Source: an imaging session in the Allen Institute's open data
# A weak picture raises most inhibitory cells in upper visual cortex

A mouse ran on a disc and watched eight photographs. Each flash of one of them evoked only a small, late response among the inhibitory neurons of its primary visual cortex. Yet when that picture repeated, almost two thirds of those neurons climbed to a higher level of activity and stayed there. A small group of strongly visual inhibitory cells went quiet at the same time. When the pictures stopped at the end of the hour, the same cells parted in the same directions.

The simplest reading is that ordinary pictures recruit a few inhibitory cells that hold down many others, and that a weak picture lets the many go. Several observations below fit that reading and some do not. The hour also held a second surprise: under three pictures, activity gradually filled the gaps between flashes, while the responses to four others barely changed.

## The circuit and the experiment

Inhibitory neurons in cortex inhibit one another as well as excitatory cells. Parvalbumin cells provide fast inhibition near the cell body. Somatostatin (SST) cells inhibit dendrites and most other inhibitory types. Cells that express vasoactive intestinal peptide (VIP) mainly inhibit SST cells. Layer 1, just beneath the surface, has inhibitory types of its own. VIP and SST cells have complementary tastes: VIP cells favour low contrast and SST cells high contrast (Millman et al., 2020, eLife).

In this four-month-old female mouse, the calcium indicator jGCaMP8s was targeted to all inhibitory types together. The recording followed 599 cell bodies (about 20 may appear twice) in eight planes, from 42 to 306 µm deep, beneath a patch 400 µm wide. That spans roughly layer 1 to the bottom of layer 2/3. Each cell was sampled about 9.5 times a second. Molecular identities were not available, so every assignment of a cell type below is a guess.

The mouse was at the training stage that introduces natural pictures into a change-detection task. A picture flashed for 250 ms every 750 ms, with grey in between, and typically repeated for about ten seconds before another replaced it. Licking after a change earned water. There were 270 changes, 19 of them with free water, and no flashes were omitted.

For the first 26 minutes the mouse reported 63 of 75 changes, while licking at 18% of comparable unchanged flashes. Then it quit, reporting only 5 of 150 changes after minute 31. It ran for 91% of the session, and its median speed doubled from 35 to 69 cm/s when it stopped working. This is therefore almost entirely the cortex of a running animal.

Activity is given as the fractional rise in fluorescence (ΔF/F), or in units of each cell's own standard deviation (SD). The "flash response" is the quick rise with each presentation, measured from the grey just before. The "sustained level" is the average across picture and grey once a picture has appeared at least five times.

## One picture splits the population

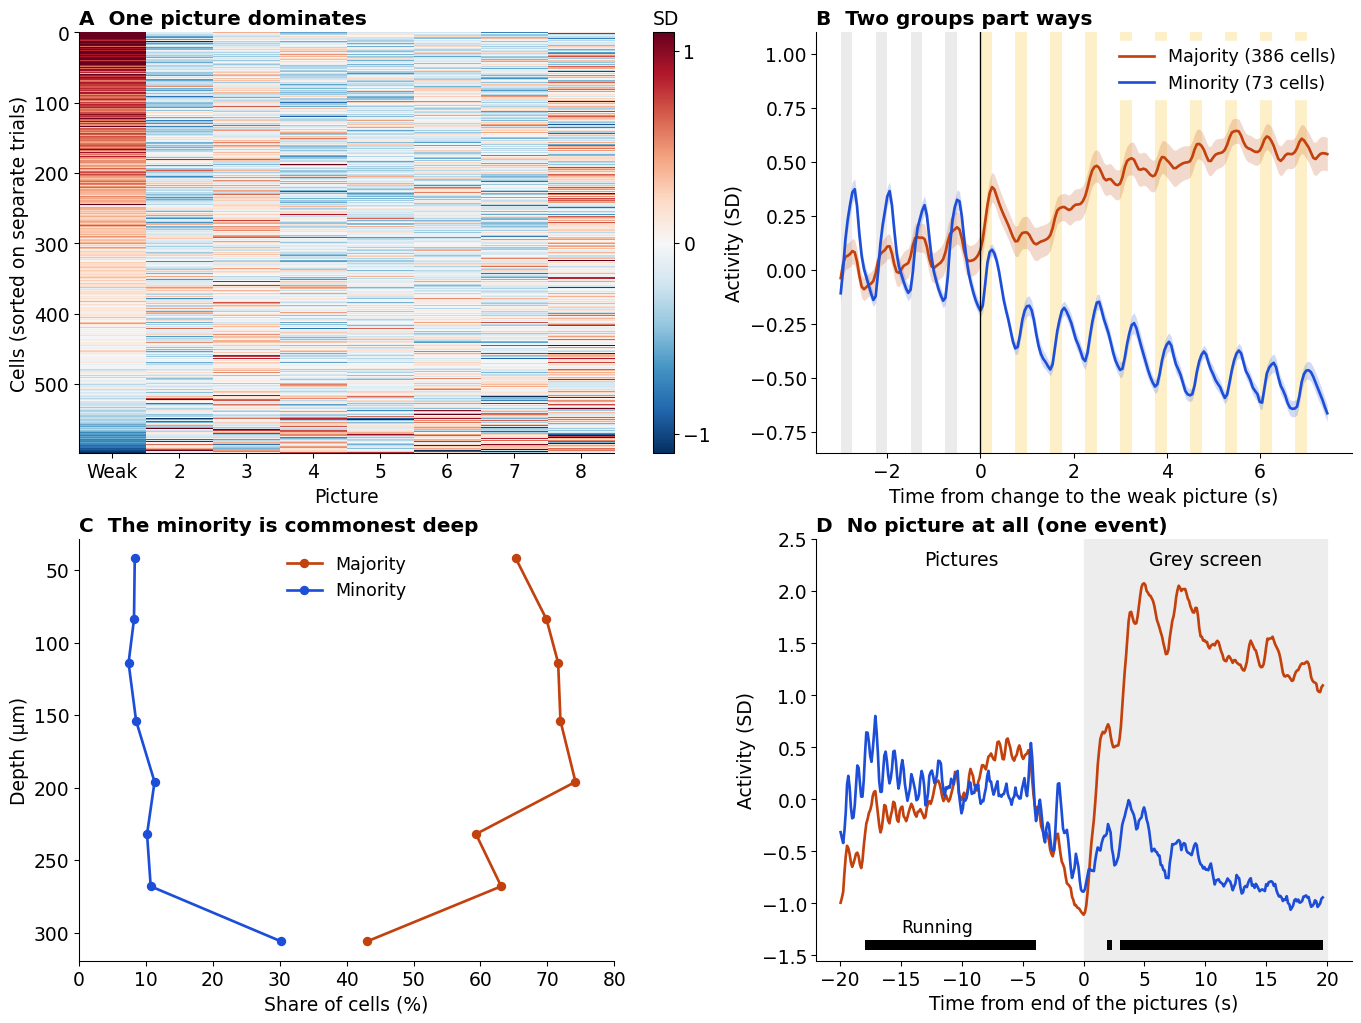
**1. Most cells are more active under a picture that evokes a small, late response.** Over the first 20 minutes, one picture produced a mean flash response of 0.12 SD, against 0.15 to 0.24 SD for the others, although one of those later fell below it. Its response also rose 30 to 40 ms later, throughout the hour. I call this the weak picture. The photographs themselves were not available, but a small, late response is what low contrast in this patch's part of the visual field would produce.

Nearly all cells (98%) had a sustained level that depended on the picture. For 277 cells, or 46%, the highest level came under the weak picture; an even split would give 12.5% (panel A). Compared with the other seven, it raised 386 cells (64%), here called the majority, and lowered 73 cells (12%), called the minority. These are two sides of a continuous range. The majority's median level went from 11% to 26% ΔF/F. The minority's dropped from 15% to 2%.

The minority were strongly visual cells. Ordinary pictures gave them flash responses of 9% ΔF/F, about three times those of the majority, and the weak picture cut this to 3%. They made up 7 to 11% of cells in each of the upper seven planes, and 30% in the deepest (panel C).

The split appeared on all 33 occasions when the weak picture came round. Of the cells that showed it in one half of the hour, over 90% kept their direction in the other half. Its size was about the same before and after the mouse quit. Running does not explain it, since speed averaged 50 cm/s under the weak picture and 53 cm/s under the rest. Nor does stray light from the neuropil, the mesh of labelled fibres around each cell. The minority dimmed while the neuropil around them brightened, and both groups' changes survived removing the neuropil signal in full. That removal did take away about two thirds of the majority's small flash response.

The majority's fluorescence took a few seconds to rise (panel B), and a few to subside after the picture was replaced. This need not mean that the circuit integrates slowly. Firing estimated from the same signals switched within about one flash, so lingering calcium, and pauses to drink, could account for the delay.

One candidate mechanism is release from inhibition. The minority behave like SST cells, which need strong visual drive, and the majority behave like their targets. The majority are too numerous to be VIP cells alone, and they include 65% of the cells in the shallowest plane. Layer 1 types probably take part; in auditory cortex, these too are controlled by SST cells (Abs et al., 2018, Neuron). Direct excitation by some feature of the weak picture remains possible.

**2. When the pictures ended, the groups parted further still.** The recording continued for 20 seconds after the last flash (panel D). Compared with earlier running at nearly the same speed, 91% of the majority were more active and 86% of the minority less so. The majority reached their highest 15-second average of the whole session. Across all cells, the response to this blank screen resembled the response to the weak picture, with a correlation of 0.60. No other picture exceeded 0.05.

A blank screen has no feature to excite these cells, which favours release. The mouse began running at the same time, but none of 21 similar starts brought the majority even half as high. Still, this was a single event, and the first break in an hour of flashes may itself have been arousing.

The blank screen before the task is harder to read. The minority were just as quiet, 0.8 SD below their level in the first minutes of pictures. The majority were about 0.3 SD brighter than in those minutes, but they dimmed gradually instead of dropping when the minority switched on. Early bleaching or waning arousal could explain that as well as inhibition can.

## The same opposition over milliseconds and seconds

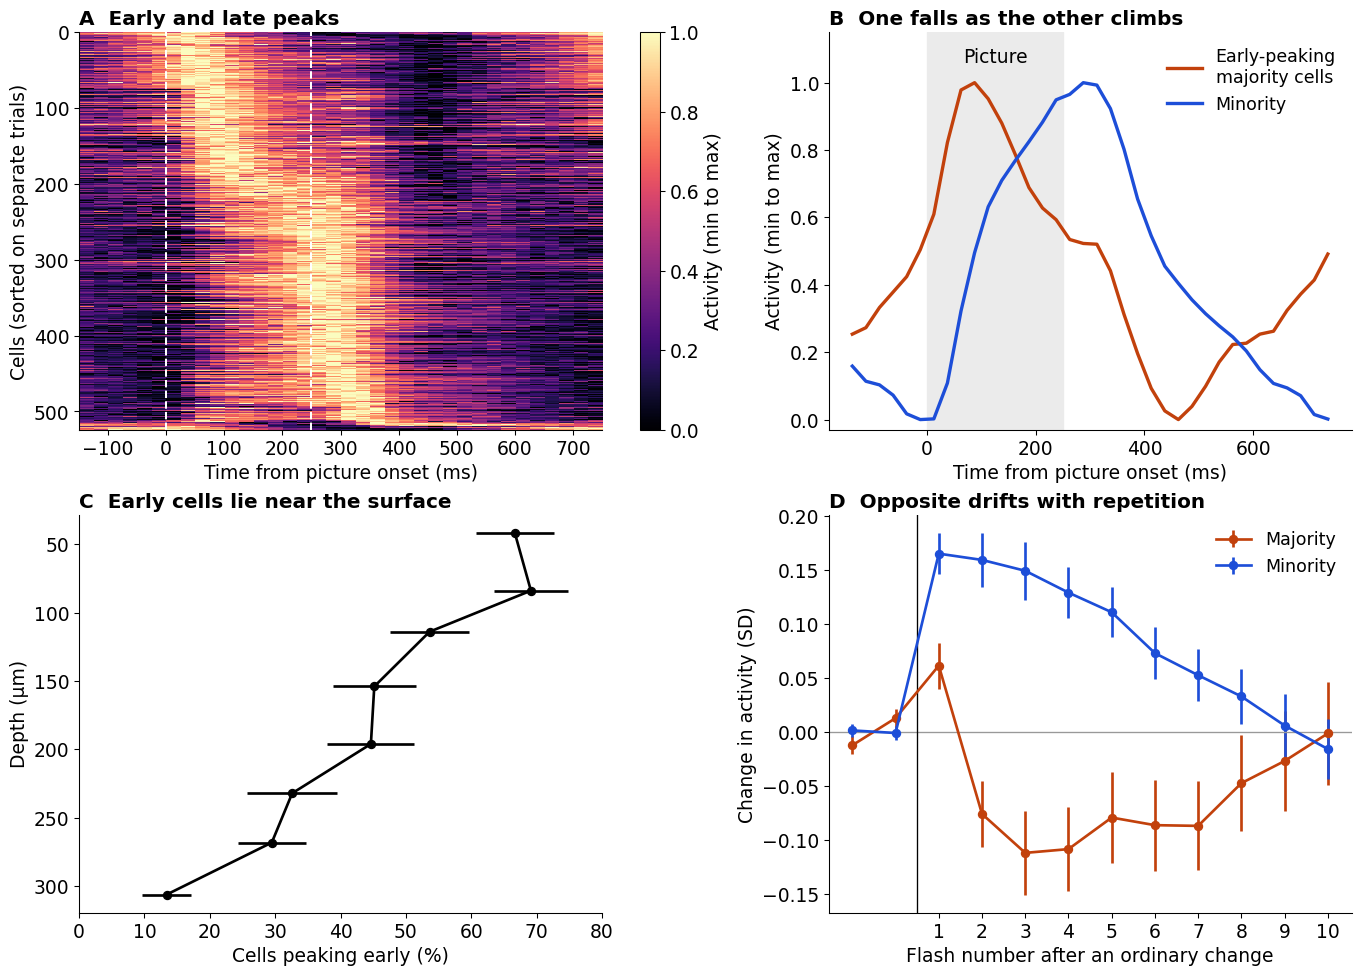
**3. Shallow cells tend to peak early in each flash and deep cells late.** Of 524 cells with a repeatable time course, 44% reached peak fluorescence early, around 90 ms after picture onset. Another 55% peaked around 290 ms, just after the picture vanished (panel A). Only nine cells peaked well into the grey interval. The early or late habit held in 91% of cells across separate sets of trials, and in 92% with the neuropil fully removed. Absolute times are uncertain by a few tens of milliseconds, far less than the gap between the two peaks.

The mixture shifted steadily with depth. Early cells made up 67 to 69% of the two shallowest planes, 45% at 150 to 200 µm, and 13% at 306 µm (panel C). Their overall share grew from 29% in the first 20 minutes to 46% in the last. Timing also tracked the split by picture: 55% of the majority peaked early, whereas 86% of the minority peaked late.

Late cells were not slow to start. The minority's estimated firing peaked near 130 ms and continued through the picture, so their calcium kept accumulating until it ended. Early majority cells turned downward while the picture was still on, reached a trough near 460 ms, and then recovered through the grey (panel B). In all, 46% of the majority were already climbing before the next flash, against 10% of the minority.

This is the sequence expected if both groups receive the first volley of excitation and the minority's output then cuts the others short. VIP cells in well-trained mice are known to ramp up between familiar pictures and to be suppressed by them (Garrett et al., 2020, eLife). A similar pattern is present here at an early stage of picture training. It need not be anticipation, because recovery from inhibition would produce the same ramp.

**4. A new picture resets the balance, and repetition undoes the reset.** At 65 changes between ordinary pictures, nearly all after it had quit, the mouse kept running and did not lick. That leaves the visual effect largely free of changes in movement (panel D). The minority jumped by 0.16 SD and slid back over about nine flashes, or seven seconds. The majority gave a brief extra response to the first flash, sank to 0.11 SD below their previous level by the third, and recovered by the tenth.

Between flashes two to four and flashes eight to ten, the minority lost 0.14 ± 0.01 SD and the majority gained 0.07 ± 0.03 SD (mean ± standard error). The more the weak picture raised a cell, the more that cell tended to gain with repetition of other pictures, with a correlation of 0.39. On average, a repeated picture thus moves the circuit a small step towards its weak-picture state.

Adaptation of the minority's input, followed by release of their targets, would explain this. It agrees with the finding that most SST cells depress during prolonged stimulation while VIP and parvalbumin cells grow more responsive (Heintz et al., 2022, Nature Communications). The two drifts were not locked together, however. Under two of the seven pictures the majority fell along with the minority. While the mouse worked, it braked at nine changes in ten, which obscures any such drift.

## Over the hour

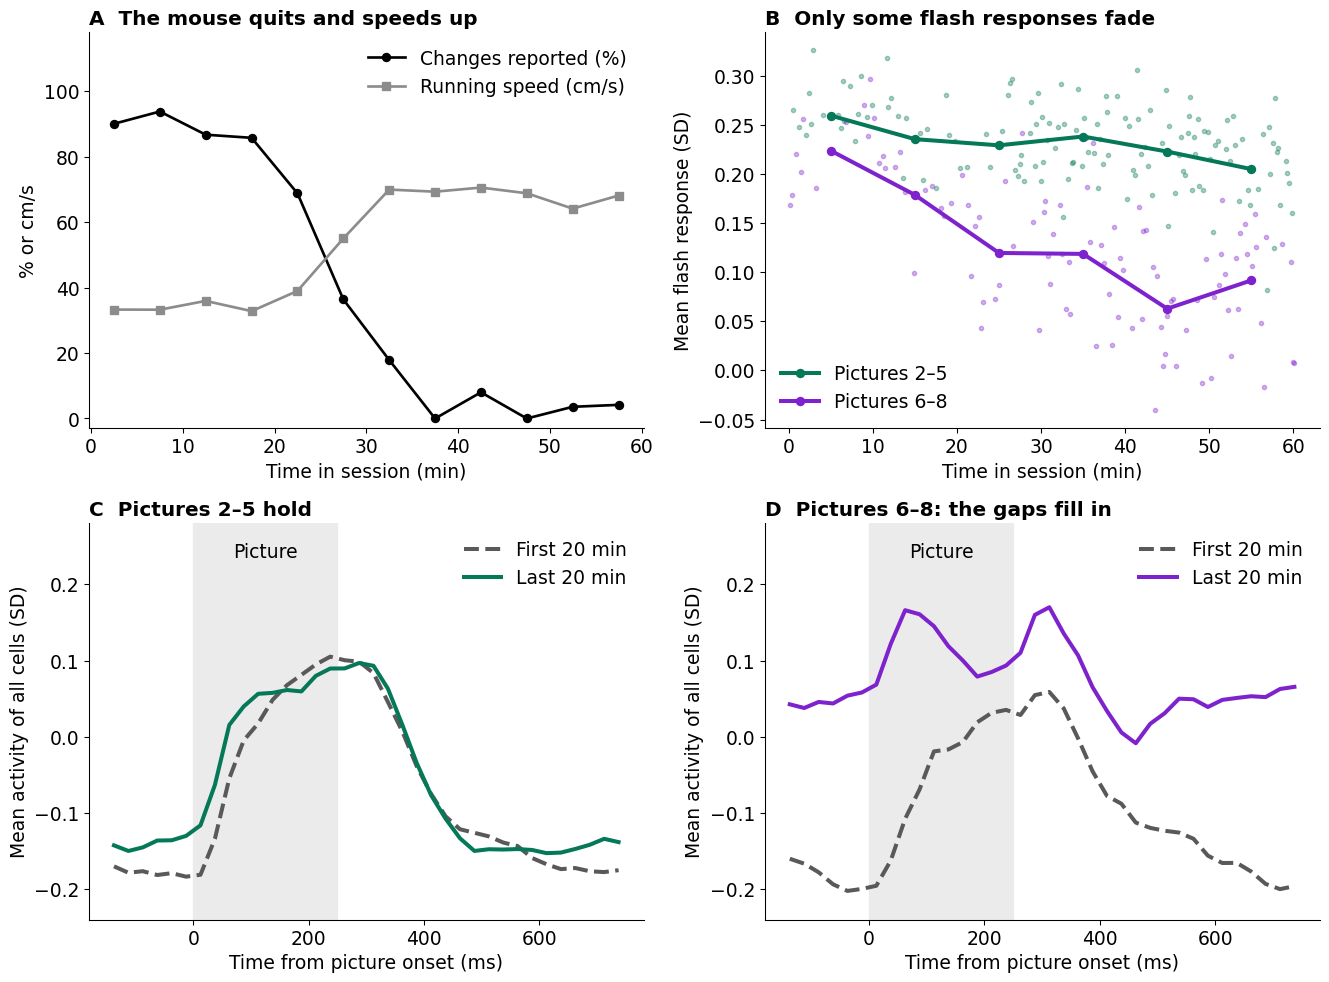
**5. Under three pictures, activity fills the gaps and the flash response fades.** Between the first and last 20 minutes, the mean flash response to four pictures fell by only 10%. The response to three others fell by 62%, from 0.20 to 0.07 SD (panel B). The weak picture lay in between, losing 44%. This grouping was made after seeing the responses, but the eight pictures differed in their rate of decline far beyond chance.

The cells did not become less active. Under the three fading pictures, activity in the grey before each flash rose by 0.23 SD, while activity during the picture rose by only 0.11 SD (panel D). Under the four stable pictures, neither moved by more than 0.04 SD (panel C). Each flash therefore stood out less from a rising background.

The fading responses also changed shape. Early in the session they filled the whole presentation. By the end they consisted of one short peak at onset and another just after offset, with a hollow between them. The majority lost 81% of their flash response to these pictures, and the minority only 22%.

Bleaching or a drifting focus would be expected to affect all pictures alike. Faster running is not the whole cause either: at speeds of 25 to 60 cm/s the losses were about 40% and 10%. The neuropil showed a similar contrast, 57% against roughly 10%, so the change extended across the local mesh of inhibitory fibres.

The decline was steepest at about the time the mouse gave up the task (panel A), and one session cannot separate disengagement from accumulated exposure. Either might weaken the inhibition that lingers after some pictures. The cause may also lie in the eye, since a wider pupil or a shifted gaze would alter some pictures more than others at this spot in the visual field. Neither pupil nor gaze was available.

The fading offers a further test of the release idea. Late in the session, one faded picture evoked an even smaller average flash response than the weak picture, 0.03 against 0.06 SD. It still drove the minority twice as well, however, and it left the majority near their average level (0.03 SD, against 0.70 SD under the weak picture). A small response overall is thus not enough to raise the majority. But the link to a quiet minority rests on one picture: among the other seven, the minority's activity did not reliably predict the majority's level.

## Movement and position

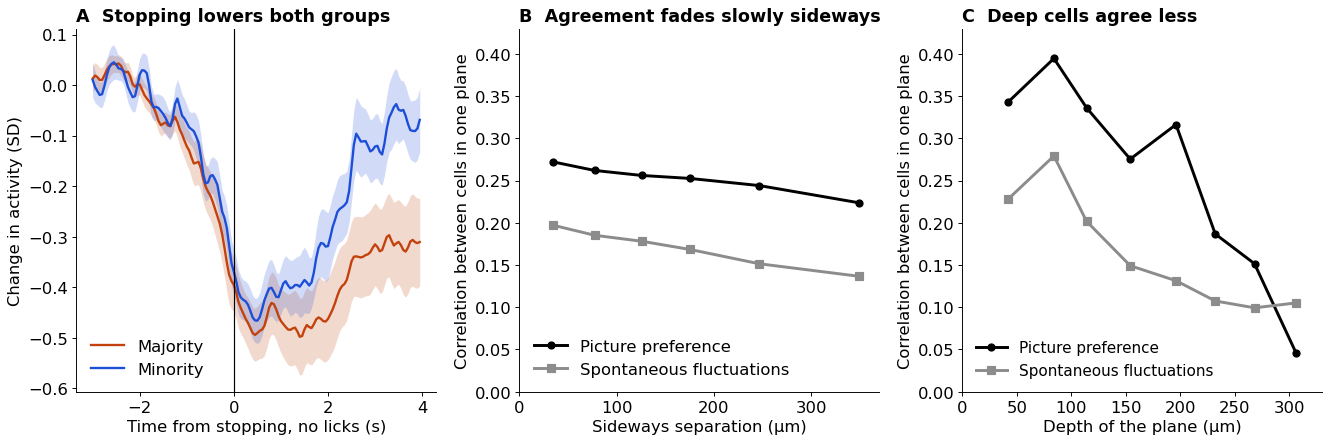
**6. Stopping lowers both groups together.** The two groups are not a simple seesaw. When the mouse halted from a fast run without licking, which happened about three dozen times, 77% of all cells fell and 1% rose. The majority dropped by 0.45 SD and the minority by 0.43 SD (panel A). Cells fell in every plane, whereas a shift in focus should brighten some cell bodies as it dims others. Two thirds still fell with the neuropil fully removed.

Rewards looked much the same. The mouse braked to drink, and about a second after a correctly reported change 83% of cells were below their previous level. Only six cells were above it. Reward activates most VIP cells in other tasks (Szadai et al., 2022, eLife). If such a signal was present here, the effect of stopping outweighed it. Before that drop, the population's first response to a change did not differ detectably between reported and missed changes.

The groups also barely opposed each other in their spontaneous fluctuations. With picture and running accounted for, pairs of majority cells correlated at 0.20, pairs of minority cells at 0.09, and mixed pairs at 0.03. Strong inhibition from one group to the other, acting alone, would make that last figure negative; it reached only −0.06 even among the most strongly split cells. Probably a shared drive related to locomotion lifts both groups, while the picture sets the balance between them. Running is known to raise VIP, SST and parvalbumin cells alike during visual stimulation (Pakan et al., 2016, eLife).

**7. Shallow cells act alike, and deep cells are diverse.** Neighbours in the same plane had moderately similar preferences among the eight pictures, correlating at 0.28. About 240 µm to the side, the similarity was still 0.25, and shared fluctuations fell only from 0.20 to 0.16 (panel B).

Depth mattered more. Within each of the two shallowest planes, preferences correlated at 0.34 to 0.40. That fell to 0.15 at 268 µm and 0.05 at 306 µm, and shared fluctuations fell from about 0.25 to 0.10 (panel C). The deepest cells resembled one another no more than they resembled the shallowest cells (0.08), although their individual preferences were just as repeatable. The decline remained with the neuropil fully removed, and with the weak picture left out.

There was also a gentle sideways map. The share of cells most active under the weak picture rose from 36% in one third of the patch to 57% in the opposite third, about 240 µm away. The level under another picture sloped the other way in all eight planes.

The likely explanation is that sideways position sets which part of a photograph a cell sees, and this changes little across so small a patch. Deeper planes probably hold a more even mixture of inhibitory types with opposing tastes. That fits work combining imaging with gene expression, in which visual responses differed mainly between the major inhibitory classes (Bugeon et al., 2022, Nature). The sideways gradient also argues against the weak picture simply arousing the mouse, which should act more evenly across the patch.

## What this session adds

In this one running mouse, the number of active inhibitory cells was no guide to the strength of their flash response. Ordinary pictures drove a small group hard, and one weak picture raised a group five times larger. The same division showed up in the timing of each flash, in adaptation over seconds and in depth, while running moved both groups together.

That the small group consists of SST cells, and that it directly restrains the large one, is a hypothesis. No connections were tested and no excitatory cells were recorded, so the net effect on cortical output is unknown. The hypothesis makes two plain predictions: the minority should express somatostatin, and silencing them during an ordinary picture should reproduce the effect of the weak one.

